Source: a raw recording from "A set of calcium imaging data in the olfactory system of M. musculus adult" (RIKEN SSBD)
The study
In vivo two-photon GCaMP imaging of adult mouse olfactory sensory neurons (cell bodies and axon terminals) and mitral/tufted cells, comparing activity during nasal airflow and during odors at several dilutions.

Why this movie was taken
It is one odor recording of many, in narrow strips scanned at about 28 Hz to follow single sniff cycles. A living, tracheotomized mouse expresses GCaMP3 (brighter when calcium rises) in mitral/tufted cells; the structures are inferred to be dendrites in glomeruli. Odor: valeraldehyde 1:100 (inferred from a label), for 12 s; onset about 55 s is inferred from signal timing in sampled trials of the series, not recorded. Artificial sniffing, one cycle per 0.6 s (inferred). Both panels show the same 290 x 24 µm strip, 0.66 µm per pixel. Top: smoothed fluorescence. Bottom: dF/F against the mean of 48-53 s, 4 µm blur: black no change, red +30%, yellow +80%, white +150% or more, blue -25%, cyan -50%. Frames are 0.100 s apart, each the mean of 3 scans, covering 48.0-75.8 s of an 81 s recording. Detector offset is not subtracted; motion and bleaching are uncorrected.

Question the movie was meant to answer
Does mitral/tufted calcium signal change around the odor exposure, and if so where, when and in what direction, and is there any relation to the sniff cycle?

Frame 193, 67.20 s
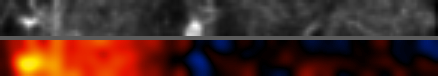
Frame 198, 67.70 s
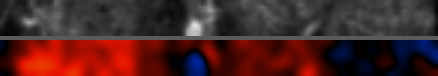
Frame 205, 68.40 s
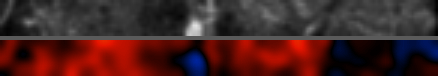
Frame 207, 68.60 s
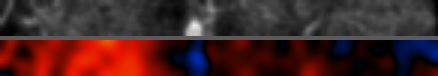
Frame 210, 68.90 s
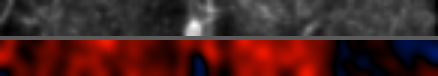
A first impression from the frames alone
At odor offset the first group's pulses jump about 0.2 s earlier in the sniff cycle within one cycle. Seen: odor bursts peak about every 0.6 s up to 67.0 s. The next small neuropil rise comes near 67.4 s, not 67.6 s, and is followed by pulses near 68.0, 68.6, 69.2 and 69.8 s that keep the new phase while shrinking. The middle territory keeps its old phase, so the two alternate. Inference: one sniff clock carries at least three phases here, namely residual first-group pulses, odor bursts about 0.2 s later, and middle pulses about 0.17 s later still. The early phase could be this glomerulus's own airflow phase, unmasked when odor ends, or the effect of residual odor at low concentration. A lower concentration would usually be expected to delay input rather than advance it, which makes the early shift notable.

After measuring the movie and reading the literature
Odor-cell rhythm shifts within the sniff after odor
In 4 of 4 repeat trials at one spot in a mouse's olfactory bulb, a region that pulsed on every sniff of a 12-second odor went on pulsing weakly after the odor ended, but about 0.13-0.18 s earlier in each sniff, while a neighbouring region kept its timing; the cause is unknown.

What could not be tested comes first. There is no airflow or valve record, no dilution, no blank and no other animal, so the cause of this shift is unknown, and everything below concerns one territory in one field.

Mitral and tufted cells in the olfactory bulb are active at particular moments of each sniff. Here the left territory bursts on every artificial sniff during valeraldehyde. The first reader noted smaller, earlier pulses after offset. They are real. In the main movie the last burst peaks at 67.0 s, the next is nearly missing, and pulses follow at 68.04, 68.64, 69.22 and 69.83 s. Against the odor rhythm they are 0.150 s early, and 0.126, 0.178 and 0.135 s in the other trials: 4 of 4. Within-odor scatter is 0.006-0.012 s. Odor-phase pulses placed on the real falling baseline move by at most 0.018 s, and the middle territory, an internal sniff clock, by at most 0.02 s. The dF/F panel agrees and all 48 position bins shift. Averaging of three scans and the display cannot make a step in one territory only.

Some details go against the first account. A first-cycle peak is detected in only 2 of 4 trials, so a jump 'within one cycle' is not general. Late pulses scatter, and one in the main movie is not early. A 0.45 s delay is not excluded.

Who carries the early pulses? The bright left element nearly stops, while neuropil about 45-75 µm to its right keeps more of its amplitude, clearly in three trials and about twofold in file 26. So the mix of active neurites appears to change. Weaker bursts alone are a poor account: burst size and phase are uncorrelated during odor in 4 of 4 trials, though the post-odor pulses are smaller than any tested, and at odor onset larger pulses do peak later. I infer a weak, earlier sniff-locked drive, from airflow or residual odor, seen once the late bursts end (about 50%). It is not plainly the pre-odor rhythm restored: raw pre-odor pulses are later and 1.7-3.3 times smaller than late post-odor ones. But my attempt to measure bleed from the middle territory failed, and a 20% correction would make the phases nearly equal in 2 of 4 trials. An unchanged early pulse hidden under the odor bursts is not favoured.

The nearest paper I opened, PMC7378796, shows that mitral/tufted phase differs between air and odor. PMC6597857 attributes small post-odor transients to incomplete clearance, and PMC4672005 reports millisecond delays, not advances, at lower concentration. What remains new is the abrupt, lasting earlier phase at offset. The likely source, Iwata et al. 2017, was not readable and may show it.

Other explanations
1. Same neurites, shorter or weaker bursts (about 15%). For: the first, largest onset pulses peak 0.07-0.09 s late and come earlier as they shrink. Against: per-cycle burst size and lag are uncorrelated during odor in 4 of 4 trials (rho 0.01 to 0.10) and extrapolation predicts at most 0.008 s in size; half-rise also advances. Limit: post-odor pulses are smaller than any odor burst, so this is an extrapolation; file 27 after 57.6 s has rho -0.55.

2. Delay of about 0.45 s instead of an advance (about 15%). For: first clear interval is 1.0-1.1 s in 3 of 4 trials; lower concentration usually delays responses. Against: small first-cycle peaks at -0.15 and -0.09 s in 2 of 4 trials. Not settled in a periodic stimulus.

3. Residual odor alone, by desorption or a shorter path (about 10%). Not testable here.

4. Offset disinhibition or reciprocal inhibition with M, which pulses about half a cycle away (about 7%). Causality untestable here.

5. Artefact (under 3%). Sniff clock, falling baseline, clipping, duplicates and assumed period were each tested and excluded; subtracting up to 20% of M changes the post-offset lag by 0.005 s or less.

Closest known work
Nearest: PMC7378796 (opened). Same: mitral/tufted sniff phase differs between air and odor and by cell type; putative mitral cells fire earlier during excitatory odor (207 vs 269 ms), putative tufted cells keep their timing. Differs: there the odor phase is earlier than the air phase; here the post-odor phase is earlier than the odor phase. Left as new: an abrupt earlier phase at offset lasting at least 7 s, after a weak or missing pulse.

PMC6597857 (opened): artificial inhalation, two-photon. Same: small transients just after odor, attributed to incomplete clearance. Differs: one inhalation per 4 s; no phase shift in the passages read.

PMC4672005 (opened): lower concentration and adaptation delay responses (medians 2.9 and 4.1 ms). Opposite sign, far smaller.

PMC3610170 (opened): apparent offset responses explained by sniff bursts; here the rhythm is steady.

PMC8059884 (opened): diverse glutamate drive, some slow return after offset; no sniff-phase jump in passages read.

PMC5719977 (opened), PMC6397952 (opened): nothing on post-offset phase in passages read.

PMC3578271 (search summary only): juxtaglomerular neurons coding odor offset.

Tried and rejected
- Sniff clock shift: rejected, M stable within 0.02 s in 4 of 4.
- Falling baseline: rejected, at most 0.018 s.
- Period misestimate: rejected.
- Display gamma or clipping, duplicate frames: rejected; 0 clipped pixels in L, 0 duplicates, dF/F panel agrees.
- Averaging of 3 scans: applied identically before and after offset and to M, so it cannot create a step in L alone (inference); it limits timing resolution.
- Bleed-through from M: rejected for post-offset pulses; unresolved for tiny pre-odor pulses.
- Motion: too small and the shift is in 48 of 48 bins.
- Burst size setting phase: not supported within odor, 4 of 4.
- Constant hidden early pulse during odor: not favoured, not excluded.
- First version of the synthetic test crashed, redone in a check.
- My first draft overstated the between-trial clock difference (0.4 s; it is about 0.3 s).
- Could not be run: unbinned 28 Hz scans, airflow or valve trace, dilutions, blanks, other animals, full 81 s.

